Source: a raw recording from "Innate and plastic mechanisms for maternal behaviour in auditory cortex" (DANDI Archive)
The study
The authors image calcium in excitatory or inhibitory neurons of the auditory cortex of female mice while playing pure tones, recorded pup distress calls or calls morphed in tempo. They ask how much of the cortex's sensitivity to pup calls is innate, and how experience with pups and oxytocin shape it.

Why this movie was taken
It is one of many recordings made to compare virgins before and after co-housing with a mother and litter. This C57BL/6 female is pup-naive, before co-housing. Prototypical calls (those with the most common interval between syllables) were played; the session label lists calls 71b, j6a and 61f, but sound times are not stored. In vivo two-photon imaging, one grey panel: a calcium indicator (type not recorded) in excitatory neurons; a cell brightens as calcium rises with firing. 232 frames, about 0.26 s apart, 0 to 59.14 s, excerpted from the middle of a longer recording (raw frames 562-795 of 1220). Running mean of 3 frames (0.8 s) and light spatial smoothing blur fast events; fixed contrast; no motion or bleaching correction. Scale not recorded; the picture may be rotated or mirrored. The excerpt was not chosen for content and may be uneventful.

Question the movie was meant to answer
Which excitatory neurons, if any, change in brightness while prototypical calls are played to a pup-naive female, when, and how alike are they?

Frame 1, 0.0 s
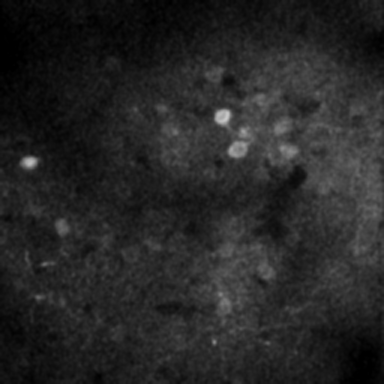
The excitatory neurons of this pup-naive female's auditory cortex are at an unknown point in their activity, because one frame cannot separate firing from a high resting signal. In auditory cortex generally, sound reaches these cells through thalamic and local cortical synapses, while inhibitory neurons limit how many fire and for how long. Spikes open voltage-gated calcium channels, and the indicator brightens quickly, then fades over roughly a second as calcium is cleared. The experiment asks whether pup calls at their usual tempo already drive these cells without pup experience.

Only a few somata stand out. Two neighbours in the main cluster have bright rims around dimmer centres, as expected when the indicator fills cytoplasm but is kept out of the nucleus. An isolated bright cell far from the cluster, and a dimmer one near it, look filled throughout; they may be cut above or below the nucleus, have indicator inside it, or, for the bright one, hold high calcium. Fainter somata sit in a haze of neuropil, the mesh of dendrites and axons, with a few short bright processes probably belonging to labelled neurites. The dark, signal-free gaps are probably blood vessels, which also shade tissue beneath them. Later brightening and decay will show which cells are firing.

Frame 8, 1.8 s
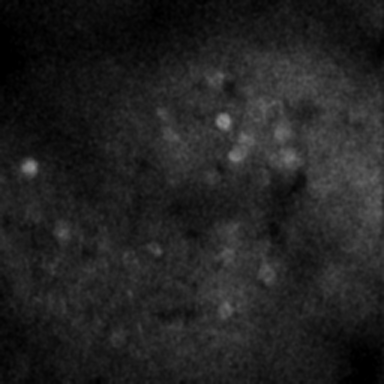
The brain tissue moves under the microscope in this interval, so most of the brightness change cannot be read as calcium. Between about 1.0 and 1.8 s, somata and vessel shadows shift together in one direction. The plane of section changes too: thin neurites vanish, faint ring-shaped somata appear beside the main cluster, and the isolated bright cell goes from oval to round. In head-fixed mice, running, grooming or a posture change can move the cortex within the skull; any of these could be the cause here, but the animal is not visible. The neuropil haze, the summed signal of many dendrites and axons, is high until about 0.8 s and then falls by about 14%, which could be fading population activity as well as the new plane. The two bright cluster neurons dim, but this is probably a different slice through them rather than a fall in firing.

The best candidate for activity is the small neuron between those two. It brightens by 0.5 s and is still bright at 1.0 s while its neighbours dim slightly, then fades as the tissue shifts. A brief burst of spikes would fit, but early drift in depth could also explain it. Nothing here can be tied to a call.

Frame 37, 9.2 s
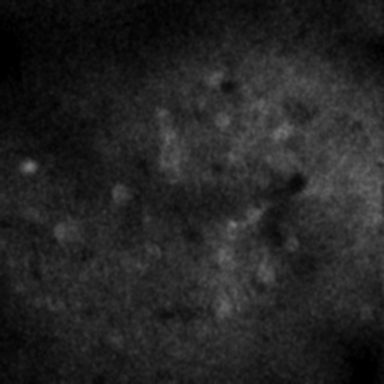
The cortex keeps moving in and out of the imaging plane, which probably explains most of the brightening and fading here. By 6.7 s the tissue is back near its 1.8 s position, and the isolated cell and a small soma in the sparser tissue are bright again, so their flicker looks like movement rather than firing.

The main cluster behaves differently. Its brightest round neuron and the touching pair below it fade over several seconds and do not recover at 6.7 s, while a neighbour near the vessel keeps its signal. Firing that tapers off could do this, as could slow depth drift; the decline is long for calcium clearance after one burst.

By 9.2 s several bodies appear together: a round soma left of the cluster, an elongated patch and somata along the vessel, whose shadow also changes shape. That points to a new depth rather than a shared call response, though the round soma, faintly visible earlier, could also be firing.

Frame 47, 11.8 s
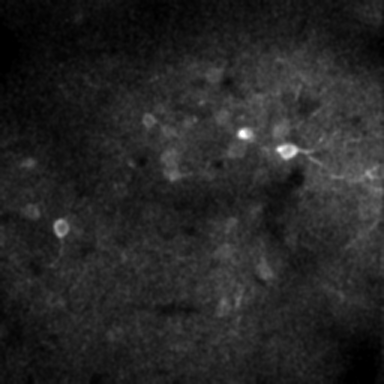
Several neurons probably fire in sequence here, although the cortex also changes depth around 10.0–11.0 s. At 9.5–10.0 s a soma at the cluster's edge, at the foot of the elongated patch, lights up with a thin process running toward the vessel, then fades in place over about 2 s. The patch itself resolves into separate stacked bodies, so it was probably partly movement smear. The neuropil signal rises by about 18% to a peak at 10.8 s, as expected if many dendrites and axons are active together. The round soma left of the cluster disappears while small ring-shaped somata emerge, so not every newly bright cell is firing.

The best candidate is the small neuron in the cluster that already brightened at 0.5–1.0 s. It rises again from 10.2 to 11.0 s and stays bright through 11.8 s, longer than a single brief burst would probably last, though its onset overlaps the depth change.

The lower neuron of the pair near the vessel follows about a second later, brightening sharply between 11.3 and 11.8 s with its process. Spikes that spread back into dendrites could light its branches too. However, a distant soma simultaneously turns from a faint blob into a crisp ring and fine neurites sharpen, so better focus probably contributes. No sound timing shows whether a call drove this sequence.

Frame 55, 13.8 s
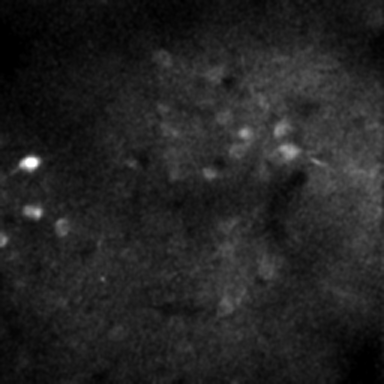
The best candidate for firing is now the isolated cell, far from the cluster. It is faint at 12.0 s, climbs steadily from 12.5 s and is the brightest cell by 13.6–13.8 s. Repeated spikes, adding calcium faster than the cell clears it, would fit this rise of about a second. A neighbour in the sparse tissue brightens earlier, peaks around 12.5–12.8 s and then slowly fades, as expected after a burst. The upper neuron of the pair near the vessel brightens more weakly, near 13.1 s, about a second after the lower one peaks. The cells are therefore active in turn rather than at one instant.

Movement still confounds this. Between 12.0 and 12.5 s the cluster's fine dendrites thin out, the ring-shaped soma blurs and loses its process, and new somata appear, so the dimming of the small neuron and of the pair's lower neuron is probably at least partly a depth change. The cluster shifts less after 12.8 s while the isolated cell keeps rising, which favours firing. However, its process appears as the neighbour's disappears, so slow depth drift remains possible.

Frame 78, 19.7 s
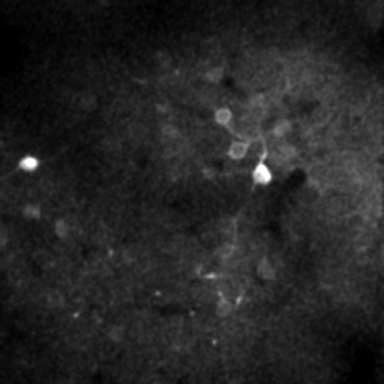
A neuron beside the vessel now gives the strongest evidence of firing so far. It is not visible at 13.8 s, but by 14.8 s it is bright, with a tapering dendrite and a thin process on the opposite side, while nearby somata and the vessel shadow barely change. It fades through 16.9 s, as expected if calcium is cleared after a burst. At 17.7 s the tissue blurs, so the dip in several cells at that moment is probably movement. The isolated cell had been fading steadily up to 17.2 s but is clearly brighter than that from 18.2 s onward, so it probably fires again.

Between 18.7 and 19.7 s the vessel neuron brightens far more, and two neighbours, faint in the same places at 13.8 s, become clear rings with bright processes. A small group firing close together would fit, with back-propagating spikes loading calcium into their dendrites. However, distant neurites and puncta appear at the same time, so a depth change probably contributes. Other somata, including the pair near the vessel, stay dim, so any response is selective, and no call timing links it to sound.

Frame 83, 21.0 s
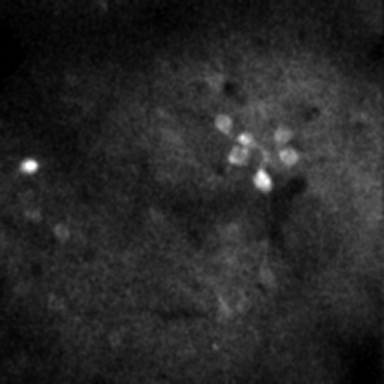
The two ring-shaped neurons beside the vessel cell probably keep firing until about 20.2 s. Their rims brighten steadily from 19.7 s while their outlines and positions hold, and their nuclei stay darker, as expected for calcium rising in the cytoplasm. Their processes and the vessel cell's dendrite brighten and appear to converge, perhaps as neighbouring dendrites running together; contact cannot be judged in one plane. The neuropil signal also peaks near 20.5 s, about 16% up, roughly 10 s after its previous peak.

Between 20.2 and 20.7 s the cortex moves to another depth. The cluster shifts together, the dendrites and far neurites drop out, and the rings become filled bodies. The small neuron that was active near 0.8 and 11 s reappears between the rings, and the pair near the vessel emerges too. The new plane helps reveal them, so the pair's dimness at 19.7 s may have been poor focus. Yet the small neuron again follows a neuropil rise by about a second, so a recurring input could be driving it. Sound can do this, and in other work sounds also evoke small, stereotyped body movements in mice (PMC9905016), so movement and input could share a cause. The vessel neuron dims but remains bright; with the plane changed, this cannot be read as calcium clearance.

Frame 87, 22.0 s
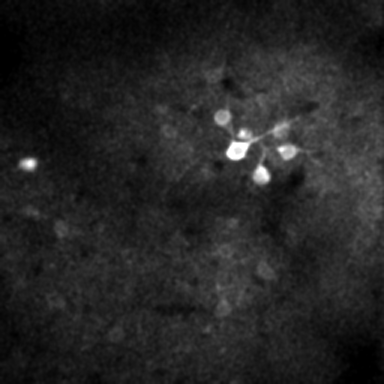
Several cluster neurons probably fire in this interval, one far more strongly than the rest. The lower ring-shaped neuron's cytoplasm brightens gradually at 21.2 s, then steeply from 21.5 to 21.8 s, and stays very bright at 22.0 s around a dimmer nucleus. A thick process leaving its soma brightens with it and can be followed past the upper neuron of the pair, as expected if back-propagating spikes open calcium channels along a dendrite. The sustained signal suggests repeated spikes adding calcium faster than the cell clears it.

The small neuron keeps rising to a peak near 21.8 s, and the pair's lower neuron brightens strongly to a peak near 22.0 s with its thin process, the same order as at 11–12 s. The recurring order fits a shared input that reaches or drives these cells at different delays.

The cortex also drifts steadily until about 21.8 s, and its depth changes: the other ring sharpens and a vessel shadow lengthens. Focus therefore probably contributes to all of these gains, but it is unlikely to explain the ring-shaped neuron's much larger one. The vessel neuron dims slightly over the same time, so the cells do not all change together, and no sound timing links them to a call.

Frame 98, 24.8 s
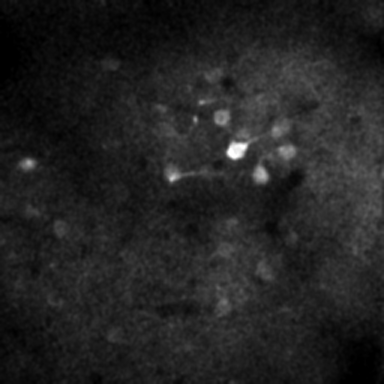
The neuron at the cluster's edge that lit up near 10.0 s probably fires again, while the ring-shaped neuron's burst winds down. The edge neuron and its process are just detectable at 23.8 s, clear by 24.3 s and still bright at 24.8 s. The process, probably a dendrite, brightens with the soma and runs toward the vessel neuron, as it did the first time. Nearby somata hold their positions, which favours firing. Two short neurites light up by 24.8 s; their parent cells are unknown. A faint distant soma also emerges, so slight depth drift is not excluded.

The ring-shaped neuron stays very bright until about 23.8 s, its nucleus masked partly because the signal reaches the display limit. By 24.3–24.8 s the dimmer nucleus is visible again and the dendrite fades, as expected when firing slows and pumps clear calcium. The vessel neuron, the small neuron and the isolated cell also decline, through clearance or slow drift. The two strong signals start about 2 s apart, so the cells do not respond in unison.

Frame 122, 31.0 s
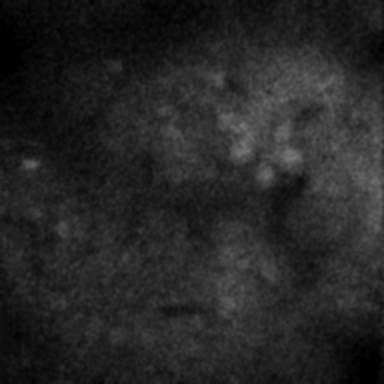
The ring-shaped neuron's long burst probably winds down, and no neuron clearly starts a strong new one. Its soma dims gradually from 24.8 to 27.9 s, and its dendrite fades early. This is slower than calcium clearance after a single burst usually is, so its spiking probably tapers off rather than stopping abruptly. The teardrop-shaped neuron beside the vessel is brighter at 26.9 s than at 24.8 s while the ring-shaped one falls, which argues against one shared response. However, its process sharpens and distant neurites appear at that moment, so focus may account for its gain.

The edge neuron fades smoothly over about 3 s, as calcium clearance after a burst would produce; its process returns only faintly at 26.9 s with the sharper view.

Between 27.9 and 28.9 s most cluster somata dim and soften together, which is mostly tissue movement, not the network falling silent. The neuropil signal then climbs by about 13% from 29.2 to 31.0 s, roughly 10 s after its last peak. By 31.0 s the cluster is blurred and shifted, and a soma faintly emerges above the ring-shaped neuron, at the place of the small neuron, while the pair's lower neuron stands out a little. A weak repeat of the earlier sequence would fit, but blur prevents a firm reading.

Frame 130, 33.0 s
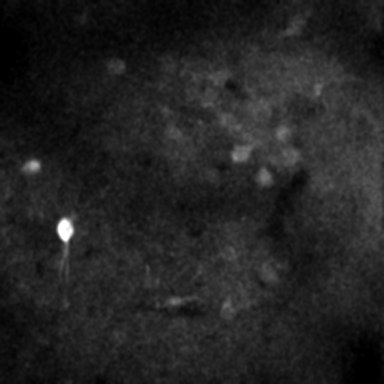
A neuron in the sparse tissue near the isolated cell fires what is probably a strong burst, the clearest evidence of firing so far. It is a faint body through 31.2 s and a dim ring at 32.0 s. It brightens by 32.3 s, then reaches the display limit by 32.8 s and stays there at 33.0 s. A thin process that splits into fine branches lights up with the soma, as expected if back-propagating spikes load calcium into dendrites. The averaging probably stretches a more abrupt onset.

The cortex changes depth mostly earlier, around 31.2–32.0 s, when neurites appear beside the lower vessel shadow and the teardrop-shaped neuron sharpens. Some drift continues: those neurites fade after 32.3 s, and a distant small soma emerges by 33.0 s. Focus alone is unlikely to explain so large a rise in one cell while the cluster stays nearly steady. The isolated cell brightens later and more weakly, so a shared drive or drift are both possible. No call timing ties the burst to sound.

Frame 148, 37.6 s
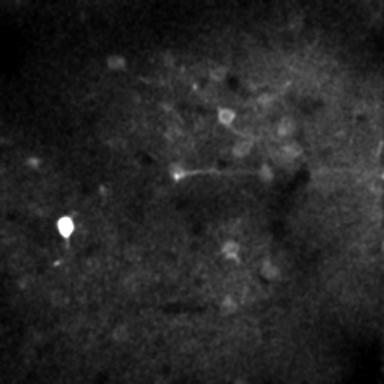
At least three neurons probably fire at nearly the same time by 37.6 s, the closest this movie has come to a shared response. One is the edge neuron seen near 10.0 and 24.6 s, its bright process again running toward the vessel neuron. Another is a ring-shaped soma whose thin process lights up with it, and the third is a soma below the cluster. None stood out at 36.9 s. Familiar somata hold their positions and most stay dim, which favours selective firing, but other neurites sharpen too, so a depth change probably contributes.

The sparse neuron stays at the display limit throughout. Sustained firing or slow calcium clearance could explain this, and saturation hides any partial decline. Its branches fade by 34.6–35.3 s as a bright spot appears nearby, perhaps a dendrite cut in cross-section by drift. The isolated cell peaks near 33.8 s and then fades, so the two do not share a time course. No sound timing links either to calls.

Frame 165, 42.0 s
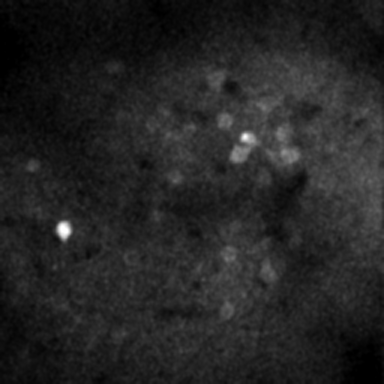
Three neurons probably complete a shared burst before a fourth joins. The edge neuron, the upper ring-shaped neuron and the soma below the cluster all peak within about 0.3 s of each other, near 38 s, which supports near-synchronous firing at 37.6 s. The lower ring-shaped neuron that burst at 22 s lags them: faint at 37.6 s, it is a bright ring by 38.4 s, peaks near 39 s and then dims. Its thick dendrite again lights up past the upper neuron of the pair, as expected if back-propagating spikes load it with calcium.

The neuropil signal rises again by about 12% to a peak near 41.2 s, about 10 s after the last one. The small neuron between the rings follows, climbing from 40.7 s to a peak near 41.7 s, and the pair's lower neuron brightens weakly by 42.0 s, the same order as near 11 and 21 s. This regular return favours a timed input over chance firing.

After 40.5 s the cortex also shifts and changes depth: as at 20.7 s, rings fill in and dendrites vanish. A movement repeated at each cycle could therefore contribute, and later fading is not purely calcium clearance. The sparse neuron finally dims at the end, through clearance, drift or both.

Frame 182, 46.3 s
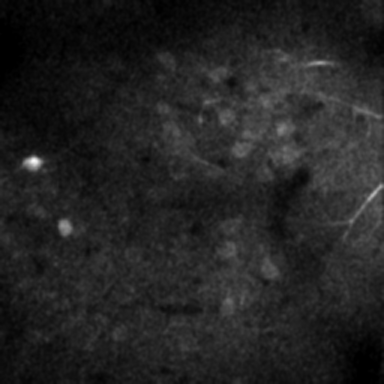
Two neurons wind down before the isolated cell probably fires again. The small neuron between the ring-shaped neurons fades from 42.0 to about 44.0 s while its lower neighbour stays visible. That fits calcium clearance after a burst and supports firing at 42.0 s, although the tissue shifts slightly at first. The bright neuron in the sparse tissue dims more slowly, through 46.3 s, holding its compact outline, so its firing probably tapers off, or slow drift adds to the loss.

Between 45.6 and 46.3 s the isolated cell, faint since about 40 s, brightens abruptly. Branched neurites beyond the vessel and fine processes around the cluster light up by the same moment, after only a few hints at 45.6 s. Near-synchronous firing, with spikes loading calcium into dendrites, would fit. Cluster somata keep their positions but look softer, so a depth change could also bring these neurites into view. Most cluster somata stay dim: any shared activation is sparse, and nothing ties it to a call.

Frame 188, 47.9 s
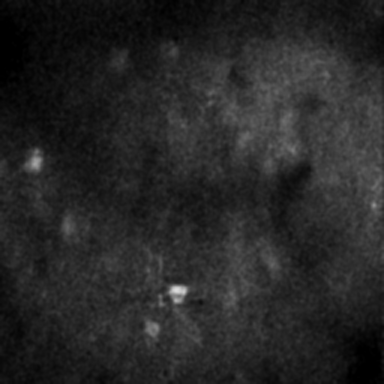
The cortex shifts and changes depth again, so most of the fading is probably not calcium clearance. The branched neurites beyond the vessel double as they fade, because moving frames are averaged, and they are nearly gone by 47.6 s. They probably passed through the plane, which weakens my suggestion of near-synchronous firing at 46.3 s. A short angled process in the cluster peaks later, near 46.9 s, then fades as cluster somata blur by 47.9 s and two faint somata emerge beyond them.

The candidate for firing is a new soma beside the lower vessel shadow. It starts as a smear at 47.4 s and is the brightest cell by 47.9 s, with thin processes nearby. A second soma below it emerges from 47.6 s. Their arrival as the vessel shadow shrinks points to a new plane; the first cell's brightness suggests high calcium, but when it rose is unknown.

The two bright cells in the sparse tissue dim and change outline together, as movement would produce, though clearance may contribute.

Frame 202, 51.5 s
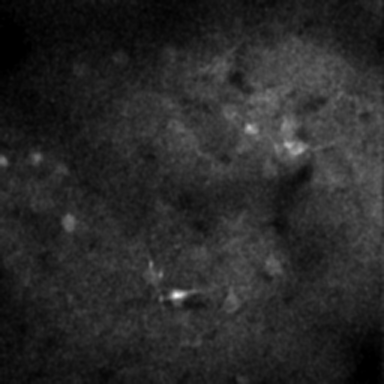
The cortex probably moves away in depth and comes back, and this sweep explains most of the change in the bright neuron beside the lower vessel shadow. Its soma reaches the display limit by 48.4 s and fills out by 49.7 s, while two thin processes near it and the soma below it fade. The processes return at 50.2 s, then the bright soma shrinks, becoming a tapered body with a thin process by 51.5 s. This probably reflects its centre passing through the plane, followed by its edge and a dendrite. High calcium remains possible, but so does strong indicator expression, so my 47.9 s firing candidate is weaker.

A faint soma emerges at the base of the two processes by 51.5 s, so they are probably its dendrites. Between 50.9 and 51.5 s the small neuron of the cluster and the pair's lower neuron, with its process, brighten together with the neuropil. These cells rose in the same company near 11, 21 and 41 s, so this is probably the same recurring activity, again about 10 s after the last. The tissue is still returning toward its earlier position and neurites sharpen, so focus contributes, and the driver is not shown.

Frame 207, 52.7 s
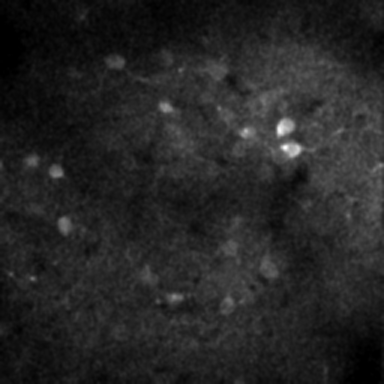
The pair near the larger vessel probably fires in sequence, although the cortex is still drifting back in depth. The lower neuron brightens first, becoming a crisp ring around a dimmer nucleus by 52.0–52.2 s, then eases slightly while its process fades. The upper one stays a soft body until 52.0 s, sharpens abruptly at 52.2 s and keeps brightening to 52.7 s. The lower neuron also led the upper one at 12–13 s, as staggered bursts in a recurring sequence would; two cell bodies at different depths entering focus in turn, along the same path of movement, could repeat that order too. The small neuron of the cluster peaks near 52.2 s and then fades, again near the start of the sequence.

Depth drift certainly contributes, because distant somata emerge one after another, from 51.7 s in the sparse tissue and from 52.5 s beyond the cluster, while the soma beside the lower vessel shadow fades. The two thin processes near it vanish by 52.0 s but the faint soma at their base persists, which supports its being their parent cell. A different small soma, at the cluster's near edge, begins to brighten by 52.7 s and is a weaker firing candidate. Without sound times, nothing ties any cell to a call.

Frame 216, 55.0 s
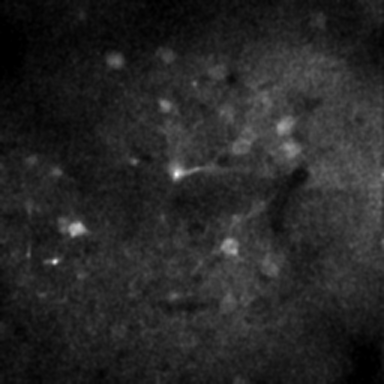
A small soma at the near edge of the cluster probably fires a brief burst. Already visible at 52.7 s, it brightens sharply by 53.3 s along with a short process, then fades until 55.0 s without moving. A rise and fall of this length fits calcium entry followed by clearance.

The edge neuron that was active near 10.0, 24.6 and 37.9 s then returns: absent at 53.8 s, it is faint at 54.3 s and bright by 54.8 s, with its thick, tapering dendrite toward the vessel. The ring-shaped soma below the cluster, its outline already clear at 53.5 s, brightens in place at 54.8–55.0 s. The same two cells rose together at 37.6 s, so a shared input or local connection could couple them, although the edge neuron's earlier signals came without its partner.

The cortex also keeps changing depth. The bright pair near the larger vessel dims and softens together, two touching ring-shaped somata emerge beside it and the vessel shadow sharpens. A sparse-tissue soma that appears from 53.5 s and briefly shows radiating processes at 54.3 s could be firing or entering focus. The cells are active in groups rather than in one synchronous response.

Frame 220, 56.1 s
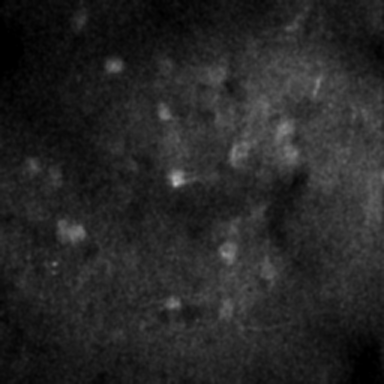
The cortex is probably moving in depth again and then sideways, so no neuron shows a clear new burst. In the edge neuron, the dendrite dims from its far end back toward the soma from 55.3 s, while the soma changes from a compact bright point to a broader body. That fits the plane leaving the dendrite and cutting more of the cell body, but calcium can also clear faster from thin dendrites than from somata. Because the same soma and dendrite have lit up and faded three times before in a nearly fixed position, firing still best explains its return at 54.8 s.

One of the two touching ring-shaped neurons, the lower ring of the cluster, is the weak firing candidate: its rim brightens around a darker nucleus until 55.8 s, while its partner fades. However, new neurites appear at the far edge and below the cluster by then, so focus may explain it.

By 56.1 s, somata across the field shift and soften together and a bright punctum doubles, as expected when moving frames are averaged. The ring-shaped soma below the cluster, already easing by 55.6 s, could be clearing calcium, but this final dimming cannot confirm it.

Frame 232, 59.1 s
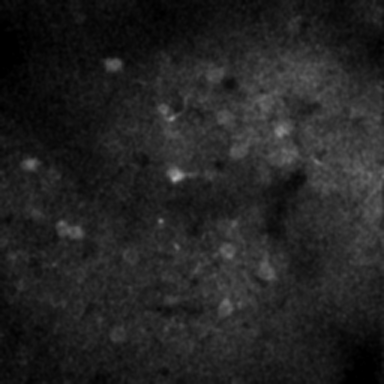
The isolated cell, far from the cluster, probably fires another brief burst. Dim at 56.1 s, it brightens by 56.6 s, peaks near 57.1 s and fades through 59.1 s, as expected for calcium entry followed by slower clearance. A touching pair of somata nearby stays about equally bright, favouring firing, but the small early shift means focus may contribute.

The cortex still changes depth. One neurite at the far edge is replaced by another at a different angle by 57.6 s, as the edge neuron's process briefly doubles through motion averaging. The soma beside the lower vessel shadow disappears, and puncta and a short, bright neurite emerge by 59.1 s.

The edge neuron stays bright for over 4 s, longer than after its earlier bursts, and its proximal dendrite recurs, so it is probably still firing or clearing calcium slowly.

Across the movie, the likely bursts are sparse and of two kinds. The small neuron and the pair near the vessel repeat in order after neuropil rises about 10 s apart; most other cells fire at their own times. A regular input would explain the first kind, but without sound times neither kind shows responsiveness or unresponsiveness to pup calls.

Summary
In auditory cortex generally, sound drives excitatory neurons through thalamic and local synapses, while inhibition limits how many fire. Spikes let calcium in, which brightens the indicator, and clearance dims it. Here, probable firing was sparse, but part of it recurred regularly.

The neuropil signal, from many dendrites and axons, rose by about 12–18% to peaks near 10.8, 20.5, 31.0, 41.2 and 51.7 s, and was already high at 0.5 s. A small cluster neuron brightened each time, at 0.8, 11, 21.8, 41.7 and 52.2 s and barely at 31 s. The lower neuron of the pair near the vessel usually followed, at 12.0, 22.0, 42.0 (weakly) and 52.2 s.

Other cells kept their own times. The vessel neuron was bright at 15 s and much brighter by 20 s. One ring-shaped neuron probably burst from 21.2 s and again near 39 s. An edge neuron lit up with its process near 10.0, 24.6, 37.9 and 55 s, the last two together with a soma below the cluster. The isolated cell brightened at about 14, 20, 33.5, 46.6 and 57 s. A sparse-tissue neuron rose at 32.3–32.8 s and stayed at the display limit until about 41.5 s.

The cortex also moved and changed depth repeatedly, notably around 1.0–1.8, 10–11, 20.2–20.7, 28–32, 40.5–42 and 46–52 s. Axial shifts of a few micrometres can change fluorescence in awake mice (PMC7318612), so individual activations remain uncertain.

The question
The movie answers this partly. Some neurons change brightness in a way firing best explains, and they fall into two groups. The neuropil, the small neuron and the pair's lower neuron share a rhythm of about 10 s and usually rise in that order. The vessel, ring-shaped, edge, isolated and sparse neurons do not keep it, and their signals last from about two to over eight seconds.

A regular rhythm is what calls played at fixed intervals would produce, but sound times are not stored, so this is a guess. Sounds also evoke small, stereotyped body movements in mice (PMC9905016), and several neuropil peaks coincide with tissue movement. Movement alone is not enough, because the shifts at 28.4 and 35.8 s brought no neuropil rise. The movie therefore gives candidates for call-driven cells, not proof of call responsiveness or of its absence in this pup-naive female.

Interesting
1. The 10 s rhythm is more regular than chance would predict over this minute. Another pup-naive female played prototypical calls tends to show neuropil peaks at a similar spacing and at similar frame counts into her recording, which hints at a shared playback schedule. Confidence is moderate that the rhythm is real and low that calls cause it; repeated arousal or movement could. Stored sound times, silent trials and a camera on the animal would decide.

2. The sparse neuron stays at the display limit for about eight seconds, far longer than clearance after one burst. Sustained firing, strong calcium buffering by abundant indicator, or poor cell health could explain it. I am fairly confident of the long signal, not its cause. Simultaneous cell-attached recording and a check for nuclear indicator would separate these.

3. The vessel neuron is invisible at 0.0 and 59.1 s, although nearby somata look similarly placed at 0.0, 19.7 and 59.1 s. Its resting signal may be very low, so counting cells from quiet periods could miss active ones. Confidence is low to moderate, since small depth differences remain possible. A calcium-independent second label and volumetric imaging would test it.

